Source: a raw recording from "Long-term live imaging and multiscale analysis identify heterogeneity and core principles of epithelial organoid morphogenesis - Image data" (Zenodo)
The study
The authors imaged many patient-derived human cholangiocarcinoma and mouse pancreas organoids for up to seven days, to measure behaviour at the level of cells, single organoids and whole cultures. Organoids were seeded as cell clusters in matrix gel in FEP-foil cuvettes, with temperature and CO2 control.

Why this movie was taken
It is one of several recordings of untreated cultures collected to document how organoids behave over time; no treatments were compared. This one shows human cholangiocarcinoma organoids. Green is LifeAct-mCherry (F-actin), magenta is H2B-eGFP (nuclei, chromatin); overlap looks white. It is a single merged panel, a maximum z-projection from a Zeiss Lightsheet Z.1 (20x/1.0), so near and far walls and neighbouring objects overlap. The authors cropped the region and time window from a longer recording. 91 frames, 30 min apart, 0 to 45 h from the first frame; time since seeding is unknown. Medium was exchanged about every 48 h, at unknown times. Scale about 0.34 µm per pixel (uncertain). Contrast is fixed; drift is not corrected.

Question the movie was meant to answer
What do the cells and the organoids they form do over about two days in culture, and what, if anything, changes in their arrangement, size, shape or position?

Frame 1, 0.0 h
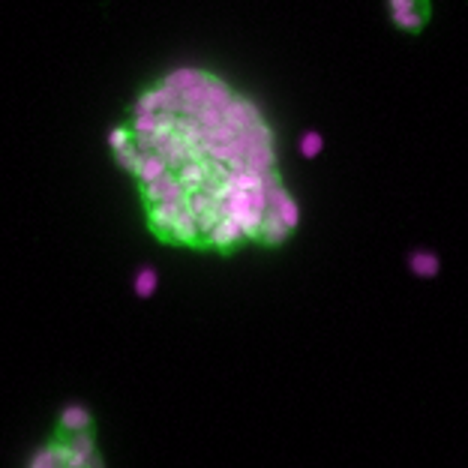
The system is a small culture of human bile-duct cancer cells, seeded in matrix gel as clusters. Cholangiocytes normally form a polarised, single-layered epithelium, joined by cadherin junctions, with apical actin facing a lumen and basal integrins gripping matrix. In other work, tumour-derived organoids keep part of this programme: they may pump fluid into a lumen, divide, shed cells, migrate or fuse. LifeAct reports where F-actin is concentrated and H2B reports nuclei, so the untreated recording can show which of these behaviours arise spontaneously.

At the start, the main organoid is a compact, lumpy, many-celled body roughly 60 µm across. Its nuclei are tightly packed, and F-actin strands run between them, probably cell borders or folded epithelium. No single open lumen is evident, though a collapsed or small one could be hidden by the projection. F-actin is strongest along one lower margin, and a lobe with H2B-bright cells bulges beside it, so the outline is not that of a tense, inflated cyst. Two smaller clusters lie at the edges of the field. Three isolated H2B-positive bodies show almost no LifeAct; they could be single cells with little F-actin or reporter, or dying cells. Motion and division cannot be judged yet.

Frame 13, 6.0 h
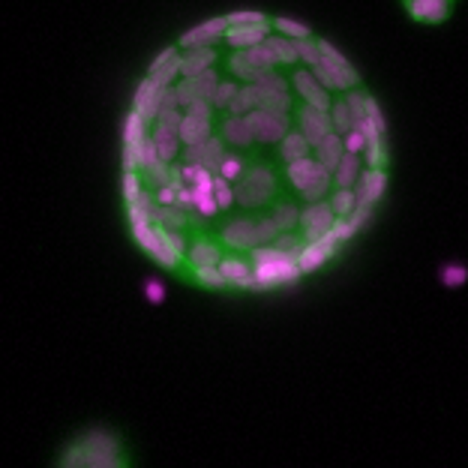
The organoid has reorganised from a folded mass into a tense, hollow cyst, probably by sealing its epithelium and pumping fluid inward. By 0.5–1 h it has rounded up and the ragged F-actin margin is gone. An F-actin ring now encloses a central lumen, with nuclei outside it, consistent with apical-inward polarity. An F-actin-rich tract still links this ring to the surface on one side until about 2 h, perhaps the last infolded or closing part of the wall. The lumen opens slowly until 2 h, swells quickly to about 5 h, then nearly stops.

Diameter rises from roughly 55 to 93 µm, about a fivefold volume gain if spherical. Nuclei flatten and spread apart, so the wall stretches and thins. Division alone could not do this in five hours; ion secretion drawing in water is likely. Human gallbladder organoids express CFTR at the lumen and need chloride to swell fully, yet swell even when CFTR is defective (PMC9171199), so the channel is open. Such quick opening favours a collapsed organoid reinflating over a lumen forming from scratch.

Small, H2B-bright bodies in the lumen are probably shed, dying cells. The expanding wall reaches one isolated body outside, which then overlaps it; incorporation is unproven.

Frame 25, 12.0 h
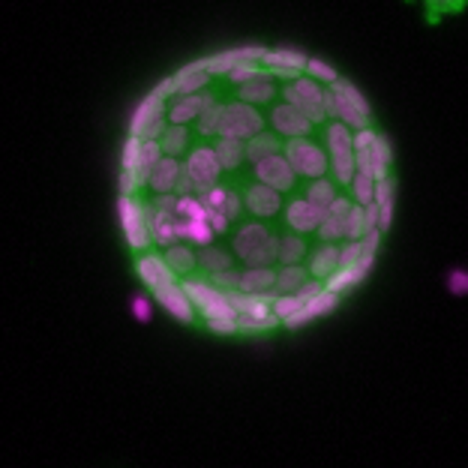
The organoid is working as a pressurised cyst whose volume is not steady: it deflates slightly, then refills. Its diameter holds until about 7 h, drifts down by 9.5 h by roughly 6%, then grows about 11% by 12 h, ending just above its earlier size. If it is spherical, that is a volume loss of nearly a fifth and a regain of about a third. At 10 h the lower wall looks thicker and its outline less smooth, as expected when tension falls. A slow leak or reduced secretion, followed by renewed ion-driven water entry, would explain this; no rupture is visible.

From 9 h, recognisable nuclei keep their neighbours, arguing against rapid rearrangement or rotation, and no clear mitosis appears. The luminal cluster of H2B-bright bodies moves with the wall, so it is probably stuck there. The outside body overtaken during inflation stays over the rim of the cyst and gradually becomes hard to tell from wall nuclei, so its fate is undecided. A different H2B-bright nucleus, in the lower wall since the inflation, shrinks to a small bright spot, perhaps a dying cell or a nucleus turning edge-on. The organoid also shifts roughly 10 µm relative to the isolated bodies, partly because it grows unevenly, perhaps also by gel deformation or migration. The upper neighbour becomes lobed, possibly blebbing.

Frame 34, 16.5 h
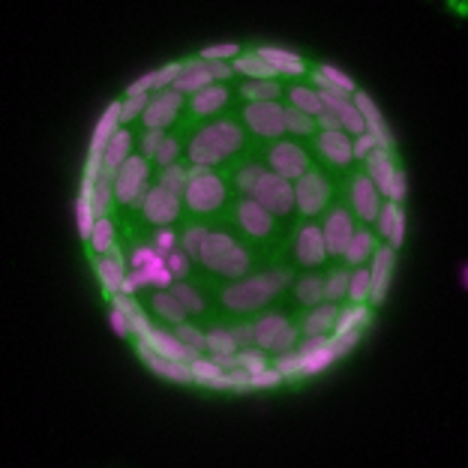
The cyst has entered a second, sustained inflation, so the epithelium has evidently stayed sealed and continued to take in fluid. Its diameter grows about 20% at a nearly constant 4–5% per hour, with no dip or rupture. That is roughly a 70% volume gain if spherical, well beyond recovery from the earlier deflation. Ion-driven water entry remains the likely engine, though pumping itself is not visible.

The cells accommodate the growth mainly by stretching: nuclei at the rim become thinner, and gaps between nuclei on the facing walls widen. The first division also appears. At 12.5 h one cell's chromatin is condensed into a bright, plate-like bar; by 13 h two smaller chromatin masses lie apart, most likely late anaphase or telophase, and by 13.5–14 h they have lost their brightness. One division adds little surface, so stretching still dominates.

The cyst also appears to push the gel. Both isolated bodies and the upper neighbour move outward, away from it. From about 15 h the nearer body lies against the wall, is carried along and flattens, so contact rather than incorporation is supported. A small F-actin spot appears beside it, perhaps a local cell response or debris. The luminal cluster of probable dead cells follows the wall outward.

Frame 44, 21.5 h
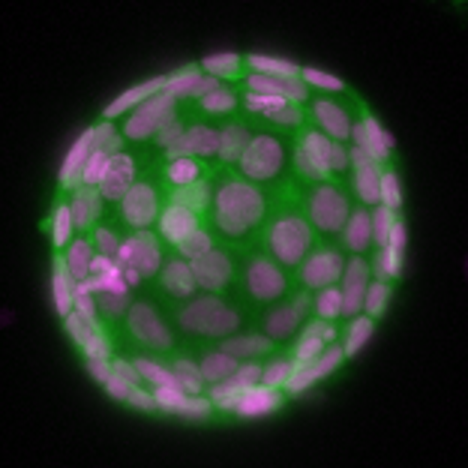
The cyst is still growing, but inflation is slowing while another cell divides slowly. Its diameter rises about 7%, mostly before 19 h, then nearly plateaus; this is almost a quarter more volume if spherical. Fluid entry may now be balanced by leakage or resistance from the wall and gel.

At 17 h the chromatin of one unusually large nucleus condenses into clumps. It stays condensed through 19 h, most likely a slow prometaphase lasting about two hours. By 19.5 h two smaller chromatin masses lie apart with a bright F-actin band between them, as expected of cytokinesis, so the cell has divided. The daughters look unequal, one small and compact and the other paler and over a neighbouring nucleus, though projection may exaggerate this. A second, plate-like figure appears at 21.5 h.

The flattened outside body can no longer be distinguished by 18 h. The F-actin spot travels about 30 µm along the basal surface, opposite to nearby wall nuclei, so it is not fixed to them; it may be a motile fragment or cell. The luminal cluster loosens, consistent with breakdown of dead cells.

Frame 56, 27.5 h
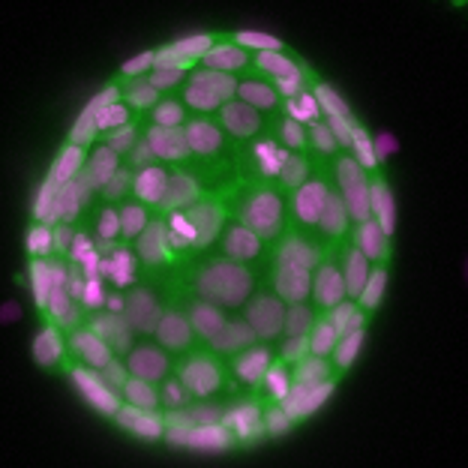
The epithelium is now clearly proliferating while the cyst keeps enlarging. At 22.5 h one cell's chromatin separates into an anaphase pair, and the plate seen at 21.5 h persists, then gives two small nuclei with F-actin between them by 23 h. Another plate at 25.5–26 h is followed by two small nuclei with F-actin between them at 26.5 h, consistent with cytokinesis. By 27.5 h several cells hold plates or clumped, condensed chromatin. The compact daughter nucleus from the earlier slow division has enlarged smoothly, as expected when chromatin decondenses.

New cells now probably help cover the growing surface, alongside stretching. The cyst lengthens about 12% but widens only about 4%, becoming egg-shaped, so its wall or gel probably yields unevenly.

From about 26 h one cell bulges outward beside an F-actin-rich notch; basal extrusion or local wall weakness could explain it. The luminal cluster still holds dense, rounded bodies, probably dying cells. On the opposite flank, a crescent-shaped H2B-positive body is uncovered as the cyst shifts away. It lies where the body overlapped during the first inflation had been, so it is probably that one, hidden in projection rather than incorporated.

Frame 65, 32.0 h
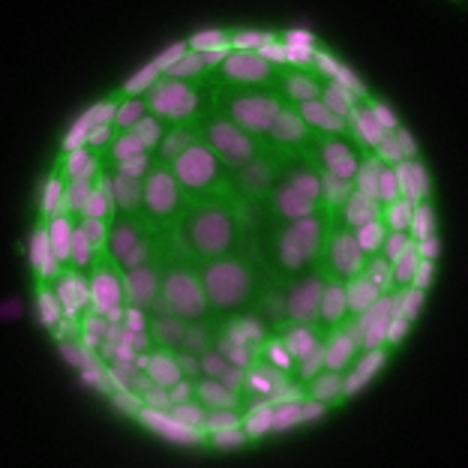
The cyst keeps taking in fluid while a burst of division adds cells to its wall, and from about 30.5 h the wall starts to move collectively. The cyst widens steadily, about 11% in total, but lengthens by only 1–2%, so the earlier egg shape rounds up. This is roughly a quarter more volume if depth followed width, and it suggests that the wall or gel yielded along the short axis.

The clumped chromatin of one cell separates into an anaphase pair by 28 h. New plates and pairs follow in other cells, and another clear anaphase is under way at 32 h.

From 30.5 h, most central nuclei of one wall travel the same way at roughly 7–11 µm/h, keeping their neighbours, although the outline and a body outside hardly move. Sliding of the epithelium, probably the start of rotation, fits better than drift, and it begins while the cyst is still enlarging.

The cell bulging from the basal side looks pale and granular by 29.5–30 h, then only small H2B and F-actin puncta remain there. It probably died and fragmented, though flattening back is possible. The luminal bodies dim and spread, consistent with continued breakdown. The wall reaches the nearby outside body, which is no longer distinguishable; its fate is unclear.

At 32 h the side walls show crowded nuclei and inner F-actin lines, perhaps an early loss of tension or an oblique view of the wall.

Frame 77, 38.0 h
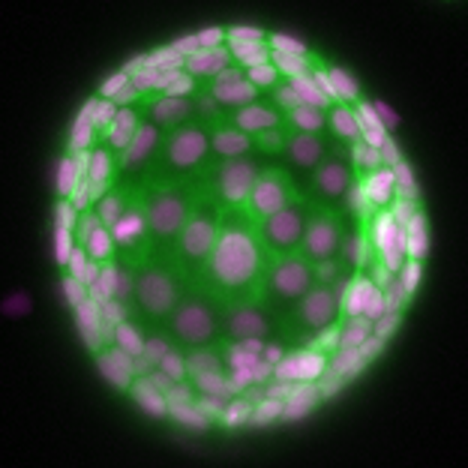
The cyst has lost pressure while its wall keeps moving collectively. Its width falls about 9%, mostly by 34 h, and its length 3–5%, or roughly a fifth less volume if depth followed width. Leakage or reduced secretion could explain this. The side walls look thicker, and F-actin grows brighter along one inner margin by 37–38 h, suggesting relaxation, folding or actomyosin contraction.

By 34–38 h the motion is well ordered: nuclei on the facing wall travel together at roughly 10–12 µm/h, keeping their neighbours, while the luminal debris moves partly the opposite way. The isolated body outside stays put, so this is not drift. Coherent rotation is likely, unlike the stillness at 9–12 h; probably basal cells crawl on matrix, though the cyst slipping in its gel is possible.

Division continues: at 33 h several cells hold plates, one rounding toward the lumen under an F-actin cap, and by 33.5 h one plate has separated into an anaphase pair. Fewer figures follow, with another plate at 38 h. An outside body reappears beside the shrinking wall, apparently unincorporated.

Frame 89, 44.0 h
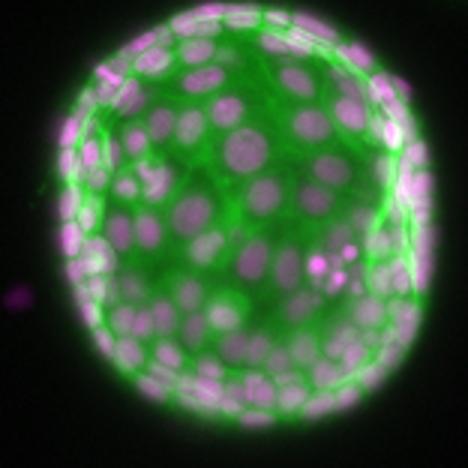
The epithelium keeps rotating as a connected sheet, but more slowly toward the end, while its loss of pressure ends. Nuclei on one wall travel together past the lumen at roughly 9 µm/h until 42 h, largely keeping their neighbours, then slow to only about 2–4 µm/h by 43.5–44 h. The luminal dead-cell cluster meanwhile moves about 40 µm, largely the opposite way, probably carried by the other wall. The isolated outside body shifts only a micrometre or two, so drift does not explain this. The nuclei change course as they go, and some bend sideways after 41 h, suggesting that the rotation axis turns. Basal crawling on matrix remains the probable drive.

The cyst's width stays nearly constant and its length grows about 5%, mostly after 42 h, consistent with modest refilling. One side stays thick, with strong inner F-actin that splits into two lines by 44 h, probably a fold or locally contracted wall.

Division continues sparsely: the plate seen at 38 h gives a separated pair by 38.5 h and two daughter nuclei by 39 h. A rounded cell with clumped chromatin at 40 h may be mitotic, and a plate appears at the rim at 44 h. The luminal debris separates into dense, round bodies, as expected of dying cells' chromatin. The outside body beside the wall remains unincorporated and does not circle with it.

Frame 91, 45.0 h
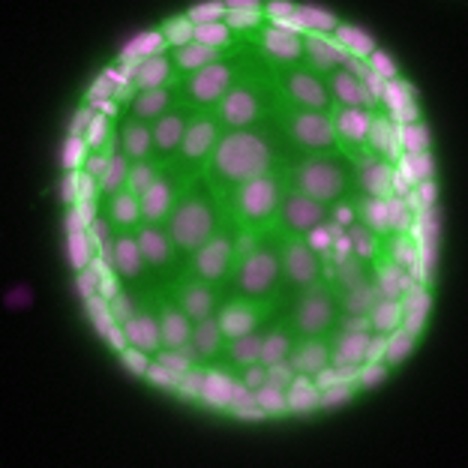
The epithelium stays sealed, but its collective motion has nearly stalled on the facing wall, while its folded side relaxes and another cell divides. At the rim, the metaphase plate seen at 44 h persists at 44.5 h. By 45 h two parallel chromatin plates lie apart across its former plane, most likely its anaphase.

The cyst's width barely changes, but the split inner F-actin lines weaken and the wall beside them thins. Local unfolding or relaxed actomyosin tension, perhaps aided by modest refilling, would explain this. Nearby, F-actin sharpens around a cell with brighter, mottled chromatin, possibly entering mitosis.

Facing-wall nuclei shift mostly 2–6 µm in the hour and no longer share one direction, while the luminal dead-cell cluster still travels about 8 µm. The isolated outside body stays put. Rotation may be pausing or turning about a new axis; an hour is too short to tell. The outside body touching the wall fades, its fate unclear.

Over 45 h, a compact organoid became a growing, dividing cyst whose volume fluctuated and which rotated late, from about 30.5 h. Fusion or incorporation of outside bodies was never demonstrated.

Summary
These bile-duct cancer cells form a closed epithelium around a lumen. Inner F-actin and the cyst's swelling suggest apical-inward polarity and fluid pumping, though neither was measured directly. From 0 to 6 h, a compact, folded organoid about 55–60 µm across opened into a hollow cyst about 93 µm across. It sagged slightly between 7 and 9.5 h, refilled by 12 h, then swelled steadily to about 19 h, stretching its cells and flattening their nuclei. The first division was visible at 12.5–13 h; a second cell, condensed from 17 h, divided by 19.5 h. Divisions clustered around 27–33 h, so new cells probably joined stretching in covering the larger surface. From about 30.5 h, while the cyst was still widening, the epithelium began to move as a connected sheet, most likely rotating. After 32 h the cyst lost perhaps an eighth to a fifth of its volume without visible rupture, and its wall looked thicker. The motion ran at roughly 10 µm/h, slowed after 42 h and had nearly stalled on the facing wall by 45 h. The cyst then measured about 125–145 µm across, roughly ten to twelve times its starting volume if near-spherical. Probable dead cells stayed in the lumen throughout.

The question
The movie answers this clearly for one organoid and partly for the culture. Cells stretched, divided, probably died and moved collectively, while the organoid changed from a compact mass (0 h) to a round cyst (12 h), an egg-shaped one with mitotic figures (27.5 h), and a thicker-walled, rotating one (38 h). Two other organoids from the same archive also opened from lumpy masses into cysts, so that step is not unique to this one. Size rose overall but fluctuated. Position shifted modestly; gel deformation, migration and drift are hard to separate. Rotation is inferred from projected nuclei and luminal debris moving oppositely while an outside body stayed nearly still. Fusion or incorporation was never shown, and neighbouring clusters left view, so culture-wide behaviour cannot be judged.

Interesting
1. Divisions were rare at first and frequent only after long inflation. Stretch can promote epithelial division through Piezo1 (PMC12571905) and might do so here, but recovery after seeding could give the same order. Low confidence. Test: block swelling with a secretion inhibitor, or deflate cysts by puncture, and count mitoses with a cell-cycle reporter.

2. Rotation began during the burst of division and about two hours before pressure fell, although the cells had kept their places at 9–12 h. Pressure loss therefore did not start it; greater cell number, or loosening of cells by division, may have promoted coordination. The order is fairly secure; the cause is a guess. Test: block division or control lumen pressure, and inhibit Rac/Arp2/3 or block β1-integrin, while tracking nuclei in the unprojected stacks.

3. Some facing-wall nuclei are far wider than their neighbours (about 15–16 versus 10–12 µm at 38 and 45 h), and one cell with a large nucleus kept condensed chromatin for about 2 h before dividing into two unequal-looking daughters. This could mean polyploidy and chromosomal instability. Low to moderate confidence, since flattening also widens nuclei. Test: measure nuclear volume and DNA content, count chromosomes by FISH, and film mitosis every few minutes.

